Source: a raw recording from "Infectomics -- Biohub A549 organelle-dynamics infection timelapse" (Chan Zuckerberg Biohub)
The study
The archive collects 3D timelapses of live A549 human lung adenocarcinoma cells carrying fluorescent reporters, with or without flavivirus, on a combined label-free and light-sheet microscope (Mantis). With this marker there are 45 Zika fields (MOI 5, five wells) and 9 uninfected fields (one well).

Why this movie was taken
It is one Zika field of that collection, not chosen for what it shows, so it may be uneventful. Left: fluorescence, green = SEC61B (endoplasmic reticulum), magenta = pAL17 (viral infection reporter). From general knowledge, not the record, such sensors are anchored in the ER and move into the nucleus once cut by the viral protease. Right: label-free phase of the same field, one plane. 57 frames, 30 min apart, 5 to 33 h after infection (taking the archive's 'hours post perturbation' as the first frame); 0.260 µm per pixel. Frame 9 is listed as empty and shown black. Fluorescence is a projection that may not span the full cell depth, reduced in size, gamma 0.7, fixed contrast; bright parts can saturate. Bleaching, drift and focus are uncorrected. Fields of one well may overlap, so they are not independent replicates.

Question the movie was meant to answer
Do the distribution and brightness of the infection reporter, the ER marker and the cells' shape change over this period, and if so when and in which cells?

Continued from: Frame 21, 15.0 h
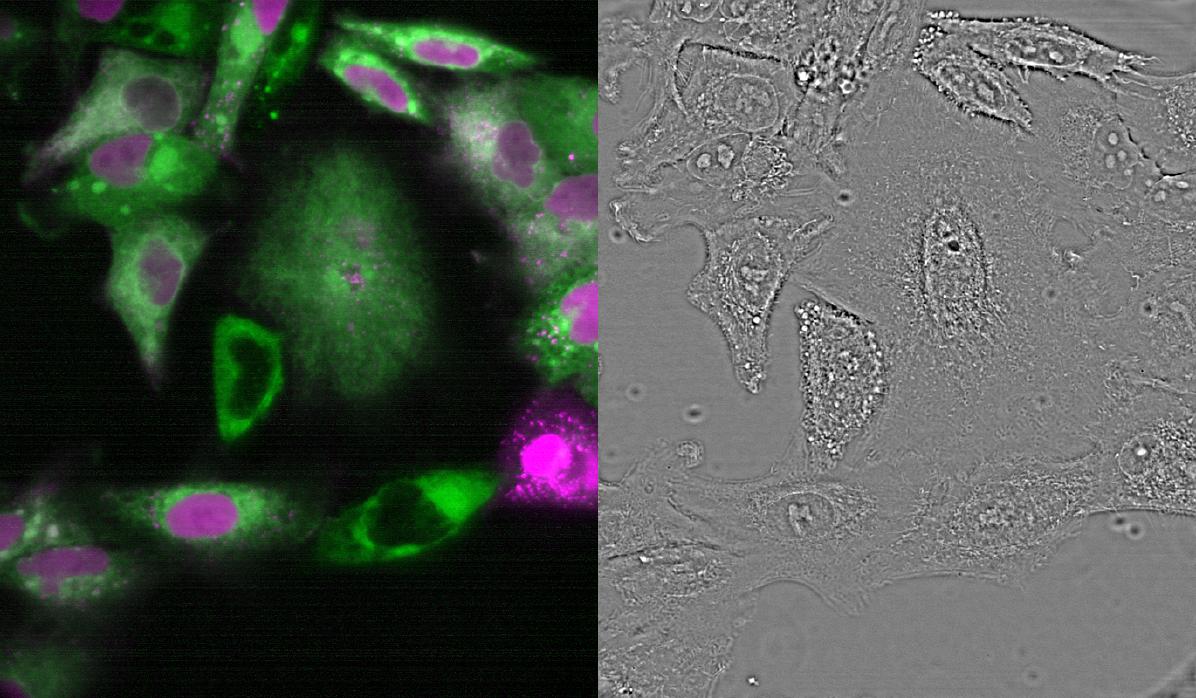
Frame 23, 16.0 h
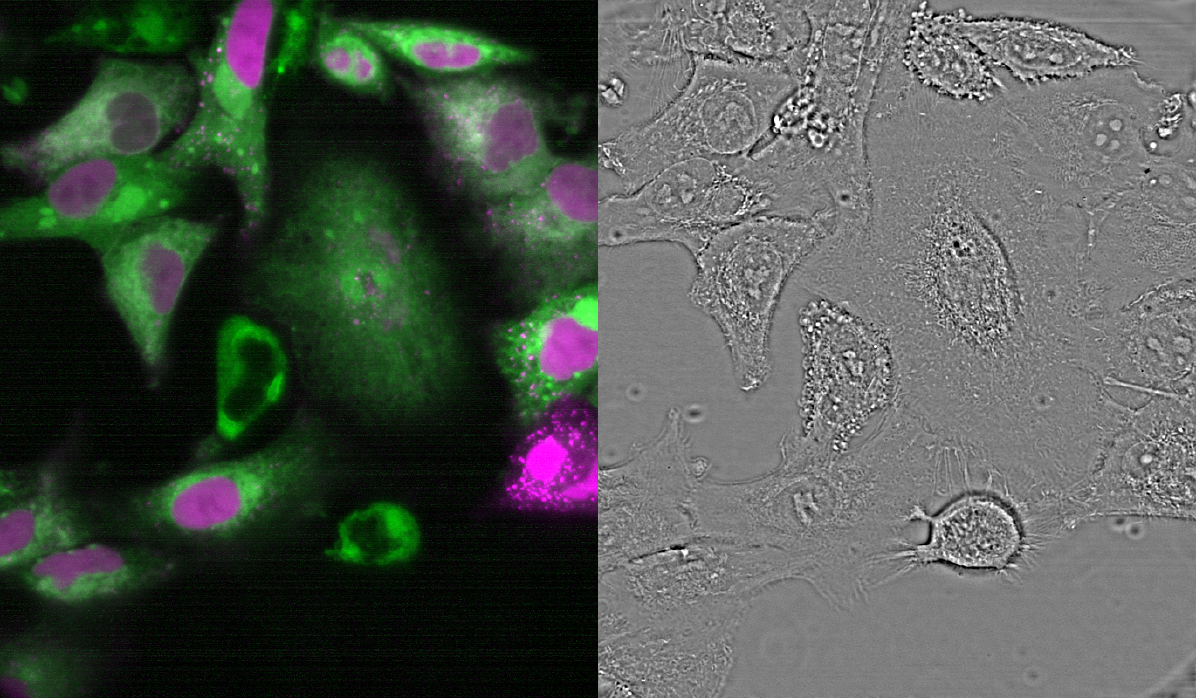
The lowest SEC61B-bright cell rounds up, most likely to enter mitosis. At 15.5 h it draws in its margin and its nuclear contents become more contrasted; by 16 h it is a refractile ball held by fine retraction fibres, with ER around a darker interior. In other dividing cells, cortical tension drives rounding while ER is kept out of the spindle region. Its smooth edge argues against blebbing death, but no chromosomes or daughters are resolved, so virus-induced detachment remains possible. The one-sided ER mass at 15 h now looks more like part of this contraction than viral remodelling.

The smaller presumed daughter also shortens, but keeps a rough edge and pAL17 inside a now two-lobed nucleus, suggesting nuclear deformation rather than mitosis. On the left, the cell with a rounded ER mass stretches out and flattens much of it, again linking ER crowding to shape. Nuclear pAL17 elsewhere, including in the spindle cell, largely holds, giving no new evidence of cleavage.

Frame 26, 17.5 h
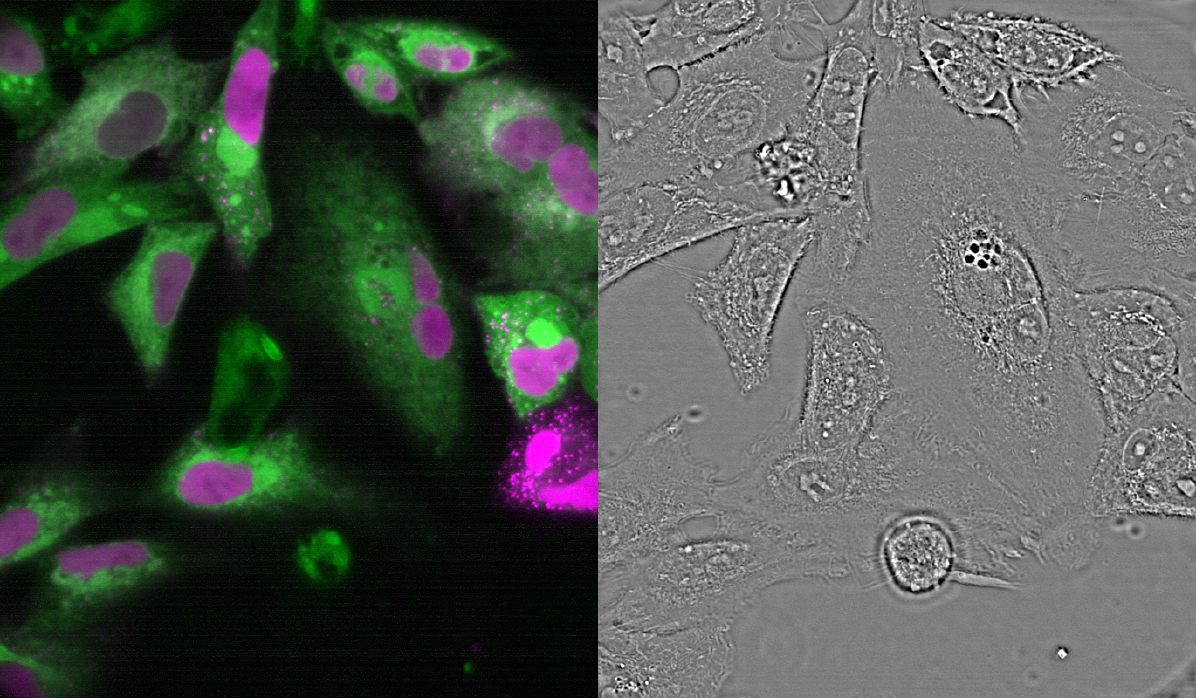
The binucleate cell brings its nuclei back into view and shows that it kept its released sensor. Its lower nucleus becomes distinct at 16.5 h and the upper by 17.5 h, both holding several times the pAL17 of the surrounding ER while fewer puncta stay at the ER-rich centre. The lower nucleus is nearly twice as bright as at 8 h, when it was equally exposed, and the cytoplasm has dropped to under a third. A change of depth alone would not do both, so sensor has moved from cytoplasm to nucleus. The cell is also refilling a cluster of round bodies beside its nuclei, matching small ER gaps, so the clearance at 15 h was not lasting and vacuolation is recurrent.

The right-edge cell keeps a rounded SEC61B mass against a bent, strongly pAL17-positive nucleus, and the upper spindle cell holds a similar mass. Viral ER remodelling is plausible in both: in other Zika-infected A549 cells, replication vesicles and ER gather on one side of the nucleus (PMC13288479). Crowding remains possible.

The rounded lowest cell stays a smooth ball without visible daughters through 17.5 h, while its SEC61B area shrinks. That weakens normal mitosis; arrest, detachment or early death are alternatives.

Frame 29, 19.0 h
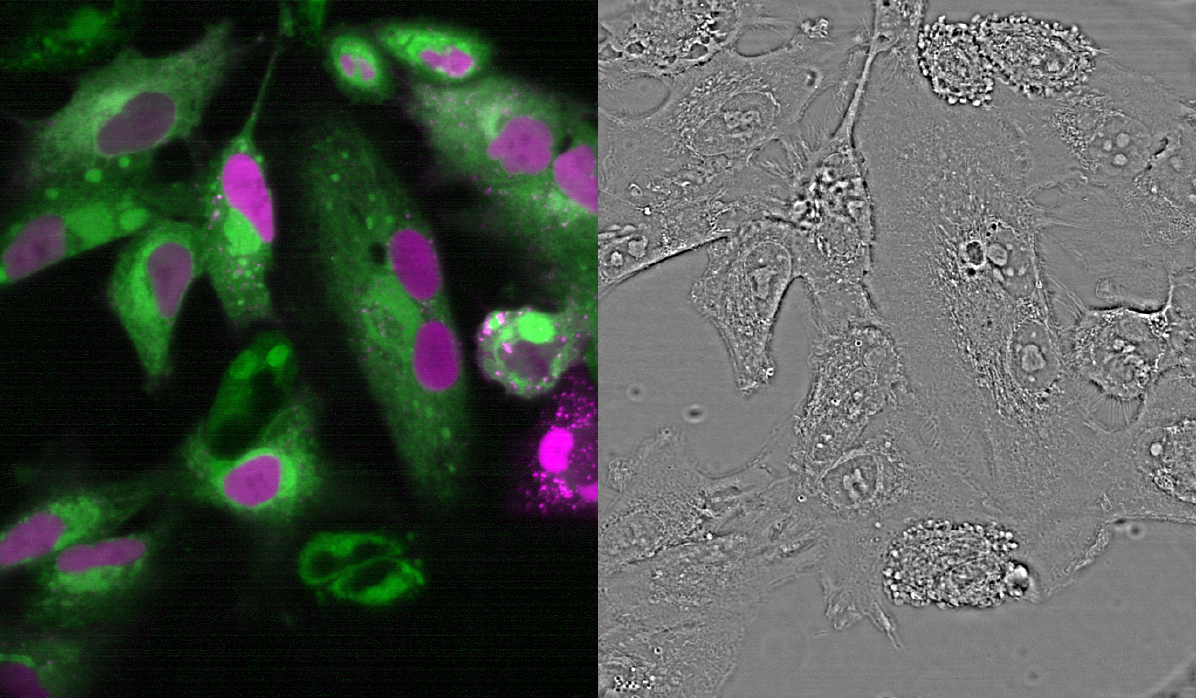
The rounded lowest cell completes division: two bodies separate by 18 h, and by 19 h they lie flattened together, each with a SEC61B-free nuclear region. This corrects my 17.5 h doubt; it was a slow but successful mitosis. Their surface blebs can accompany respreading. The two upper presumed daughters also contract and become covered in blebs, but keep pAL17-positive nuclei, so stress or early death is possible there.

The binucleate cell holds steady nuclear pAL17 through 19 h. Its nuclei enlarge in outline as ER slides off them, without brightening further. Its round bodies dwindle to one prominent vacuole.

The right-edge cell abruptly rounds between 18.5 and 19 h, losing most nuclear pAL17 as cytoplasmic signal rises. Nuclear-envelope breakdown at mitotic entry fits, as does rupture during death. Its SEC61B mass is still present at 19 h. Similar compact bodies appear in the middle and left cells. Uninfected cells with the same reporter seldom show such smooth, sharply bounded masses, so viral remodelling is likelier than ER whorls caused by SEC61B overexpression, though no viral stain confirms it.

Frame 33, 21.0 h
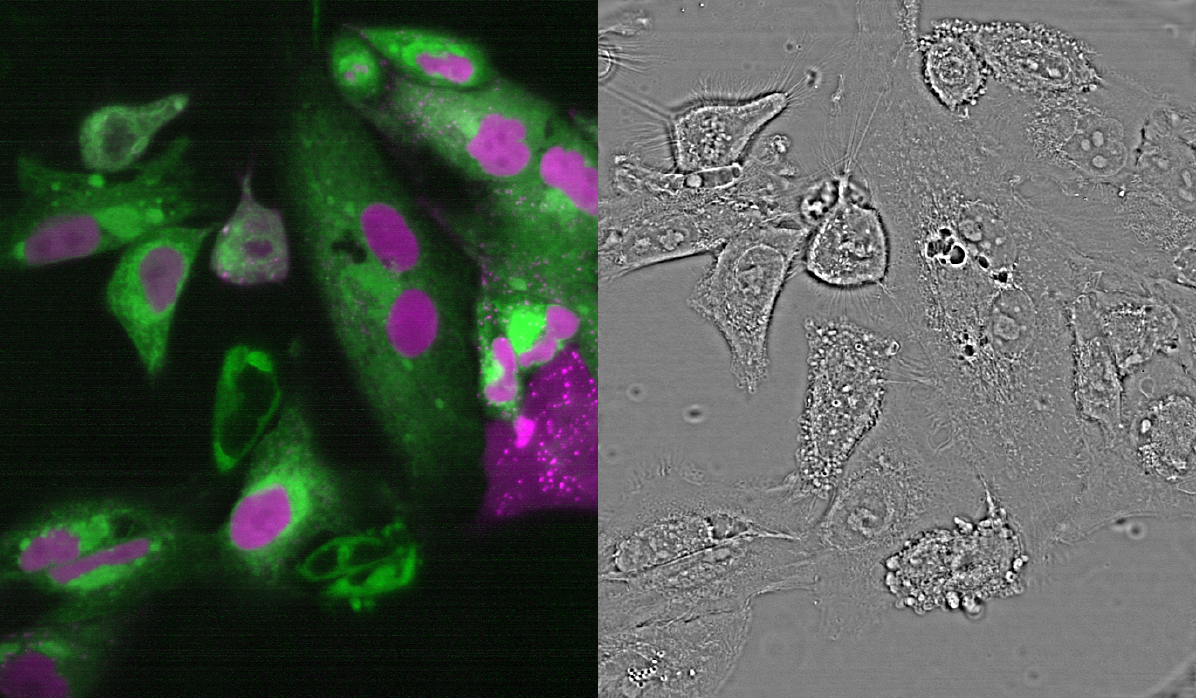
The right-edge cell completes mitosis: it constricts at 19.5 h and by 20 h has two daughters whose nuclei have already regained pAL17. This rules out the death I allowed at 19 h. The fast return suggests a soluble, importable sensor that spills out at envelope breakdown and re-enters new nuclei, consistent with prior cleavage but not dating it. No distinct SEC61B mass shows during constriction, yet each daughter has one by 20 h, larger in the upper; it either re-forms within half an hour or left the imaged depth. Both nuclei then become bent or lobed.

The pAL17-rich cell beneath them loses its nuclear sensor differently. Its bright nucleus breaks into lobes at 20 h, and by 21 h pAL17 floods the flat cytoplasm evenly while the cell stays spread. Nuclear rupture without mitosis fits, though part of the cell lies outside the field.

The upper spindle cell abruptly loses nuclear pAL17 to its cytoplasm at 20.5 h, then contracts around a dark centre as its ER mass disperses. A dim-nucleus cell, above the upper-left cell with the ER masses, does likewise by 21 h. Both leave retraction fibres, so mitotic entry is likely, though rupture with early death remains possible.

The binucleate cell sustains its nuclear pAL17 and regrows a vacuole cluster. The lowest daughters remain blebbed, their ER increasingly ragged, suggesting stress; the middle SEC61B-bright cell narrows and roughens.

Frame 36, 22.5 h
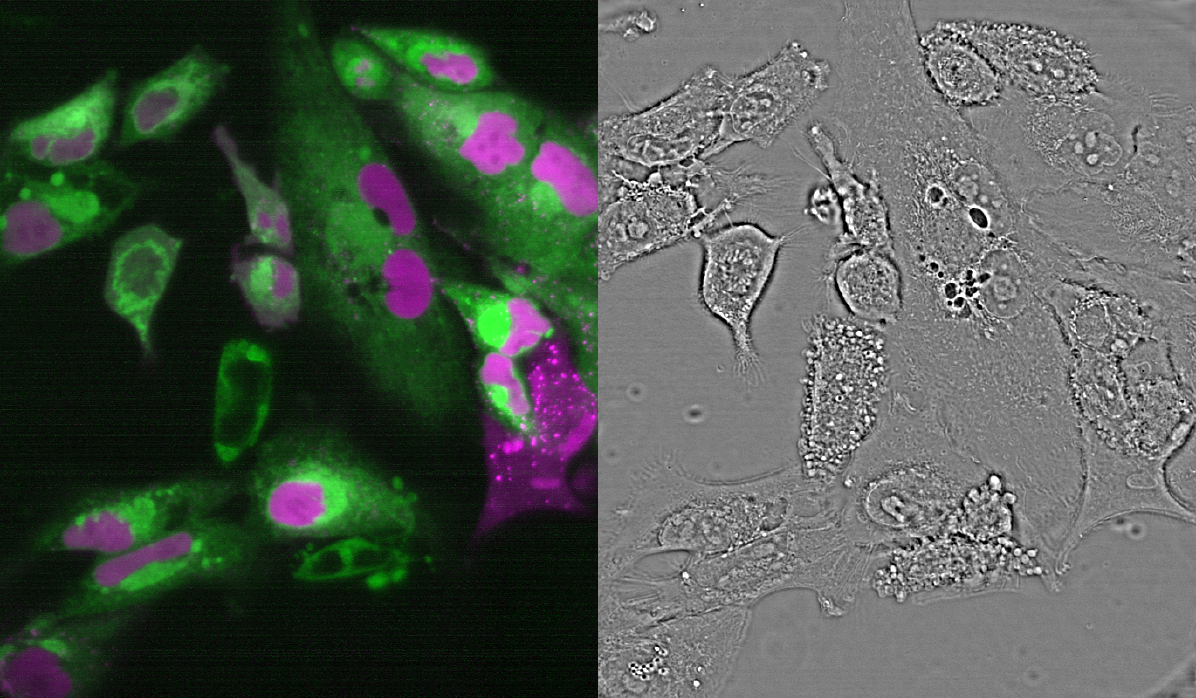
Two more cells complete mitosis, which argues against the rupture and early death I allowed for them at 21 h. The dim-nucleus cell at the upper left separates into two bodies by 21.5 h, and both respread with pAL17 back in their nuclei by 22 h. The upper spindle cell, beside the binucleate cell, rounds into a ball at 21.5 h, divides at 22 h, and by 22.5 h is two daughters that have also regained nuclear pAL17. ER gathers again beside some daughter nuclei, so a mass can dissolve and re-form. A third cell, to their left, swaps nuclear pAL17 for cytoplasmic signal at 22.5 h as it contracts, probably entering mitosis. Such losses track envelope breakdown, not lower viral activity.

The pAL17-rich cell at the right edge stays spread with its sensor diffuse and no bright nucleus, unlike these dividing cells, which supports a ruptured nucleus.

The right-edge daughters retain dense ER masses pressed against their nuclei, keeping viral remodelling plausible there. The binucleate cell holds its nuclear pAL17 while its shifting vacuoles appear to indent both nuclei. The middle SEC61B-bright cell is now covered in blebs or granules, its ER confined to a thin rim, which revives degeneration; its undetectable sensor cannot say whether infection is responsible.

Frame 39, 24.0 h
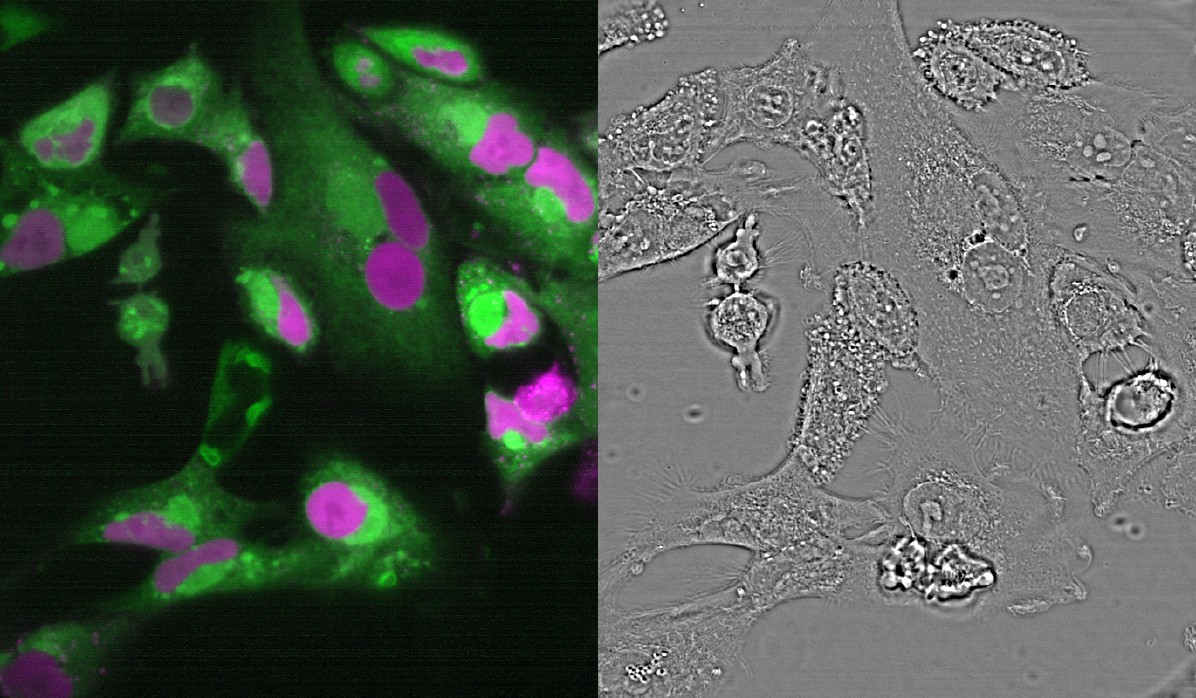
The lowest daughters probably die by apoptosis, about five hours after dividing. They burst into grape-like, SEC61B-containing blebs at 23 h, then collapse into refractile clumps with little ER signal by 24 h. The 19 h respreading explanation for their blebbing therefore no longer holds, but their undetectable sensor cannot tie the death to Zika.

The left-hand cell confirms mitosis: it is a smooth ball from 23 h and by 24 h two bodies joined by a thin bridge, with pAL17 not yet back in nuclei. The pAL17-rich, SEC61B-poor cell stays spread until 23.5 h, then abruptly contracts into a refractile ball. Its nucleus had already lost the sensor about three hours earlier without rounding, so death is likelier than mitotic entry.

The binucleate cell holds its nuclear pAL17, and its lower nucleus rounds out as nearby vacuoles shrink, supporting mechanical indentation. The right-edge daughters keep sharply bounded ER masses denting their nuclei, and a similar mass persists in a newer daughter beside the binucleate cell. In other work most Zika-infected A549 cells had such one-sided replication clusters by 24 h (PMC13288479), so viral remodelling is the leading explanation.

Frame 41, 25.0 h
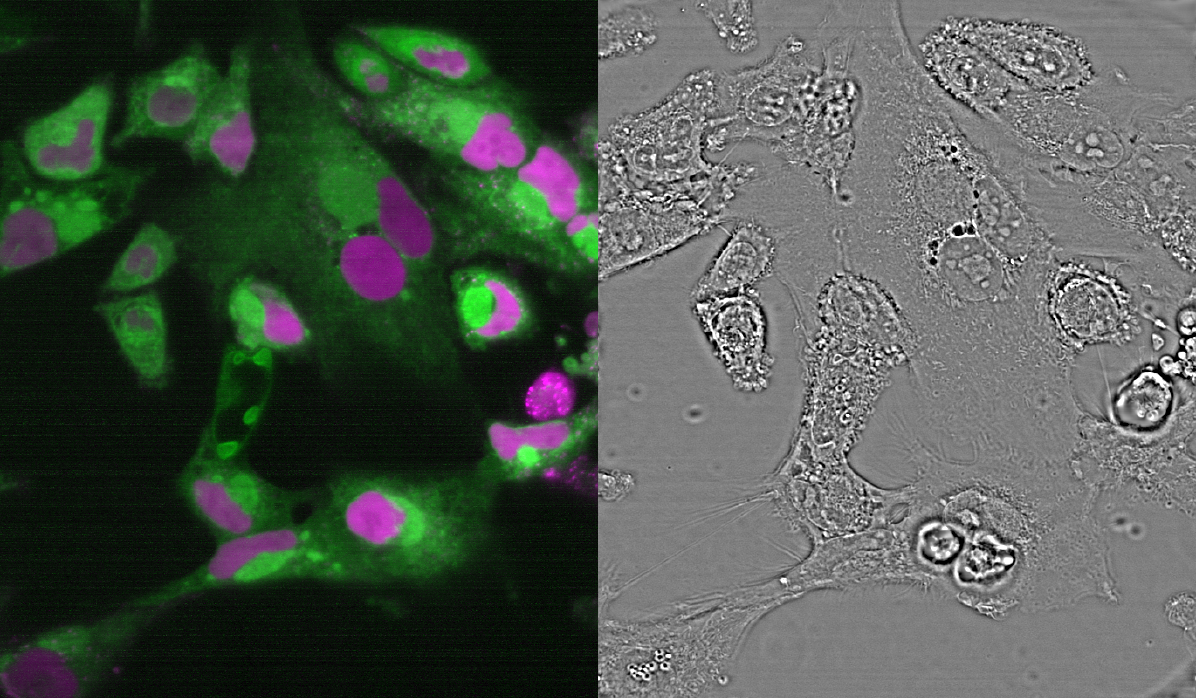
The left-hand pair finishes mitosis. Its daughters respread into angular cells by 24.5 h, when pAL17 begins to show in both nuclei, and by 25 h the nuclei hold more than twice the surrounding signal, fitting gradual re-import as the envelopes re-form.

The pAL17-rich, SEC61B-poor cell is probably dying rather than dividing: its ball shrinks without splitting, and its pAL17 breaks into bright dots. SEC61B-containing blebs appear next to it at 24.5 h and probably come from another dying cell, since this one carries little SEC61B. The lowest daughters' remains condense into rounder bodies, supporting apoptosis.

The middle SEC61B-bright cell stays attached with a thin ER rim and ring-like ER bodies while rounded vesicles appear in phase, so its decline is slower than that apoptosis.

The upper right-edge daughter contracts, its nucleus wrapped around the dense ER mass yet still pAL17-positive. The binucleate cell now holds a rounded, more diffuse ER patch beside its upper nucleus, possibly viral remodelling, with nuclear pAL17 sustained.

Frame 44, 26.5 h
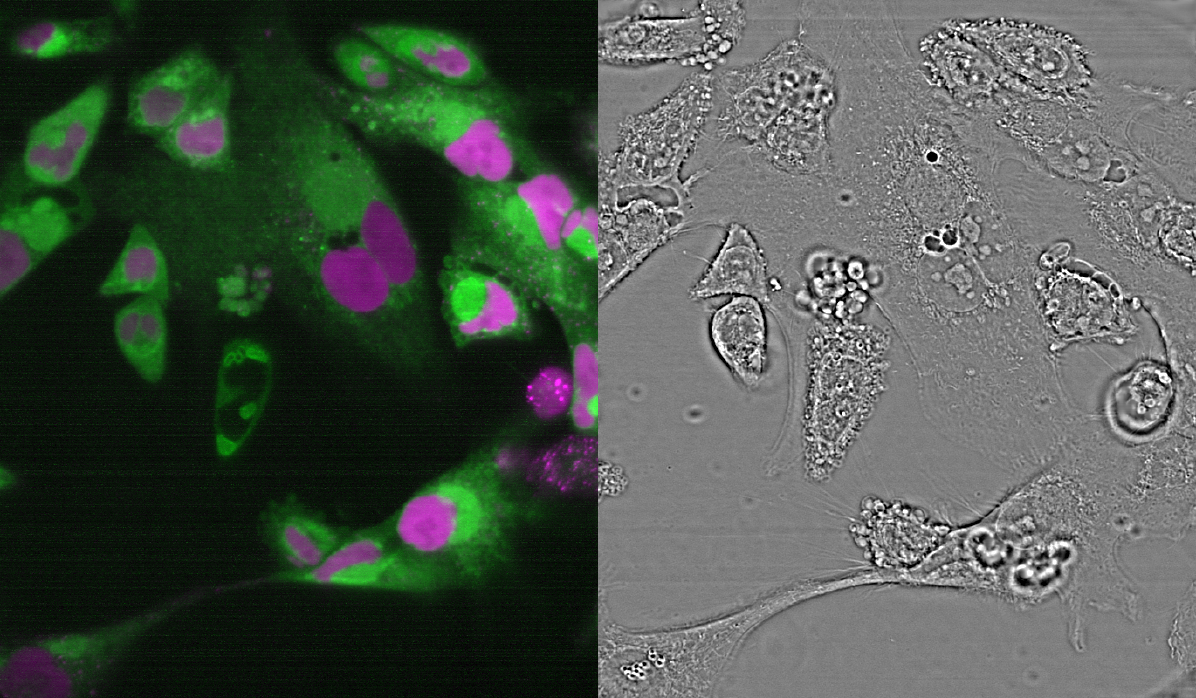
A cell with nuclear pAL17 and a dense ER mass now breaks apart, probably by apoptosis. The cell next to the binucleate cell, apparently one of the daughters from the 22.5 h division, holds a smooth nucleus until 25.5 h. The nucleus turns angular at 26 h, and by 26.5 h the cell is a cluster of refractile bodies with SEC61B in the fragments and little pAL17 left. The sensor suggests viral protease activity here, unlike in the lowest daughters, but one death cannot separate infection from mitotic or reporter stress.

The middle SEC61B-bright cell loses its lower attachment yet keeps its outline and ER rim, so its decline remains slower. The cell below it recoils and becomes granular and blebbed, with a smaller nucleus that still holds pAL17; detachment or early death could explain this.

The upper right-edge daughter keeps its sharply bounded ER mass and forms marginal, ER-lined blebs, a possible sign of stress. The binucleate cell sustains its diffuse ER patch and nuclear pAL17, while vacuoles again press a notch into its lower nucleus.

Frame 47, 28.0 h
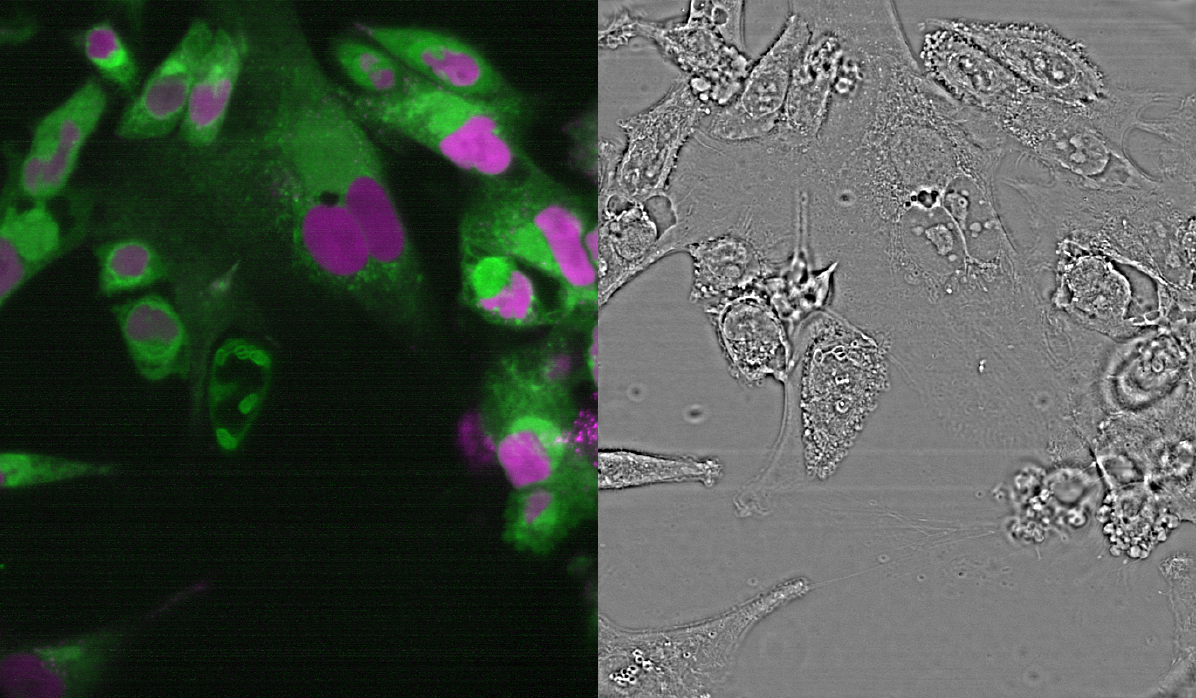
The blebbed cell in the lower group now most likely dies by apoptosis, favouring death over the simple detachment I allowed at 26.5 h. By 27 h its SEC61B network is gone and small round pAL17-bearing bodies replace its nucleus. Its elongated neighbour then loses the long connection toward the lower-left cell and shortens by 27.5 h, leaving fine fibres; tension probably drives this recoil. It and the adjacent ER-mass cell bleb but still hold nuclear pAL17, so stress has not visibly opened their nuclei.

The dying cell next to the binucleate cell breaks into SEC61B-positive beads at 27 h, then shrivels into a spiky, weakly fluorescent remnant still held by adhesions.

The upper right-edge daughter respreads with its ER mass intact, while its nucleus becomes more lobed and ER strands border growing gaps, possibly vacuoles. The middle SEC61B-bright cell stays attached with ring-like ER bodies. The binucleate cell keeps its ER patch and nuclear pAL17, so sensor release does not predict imminent death.

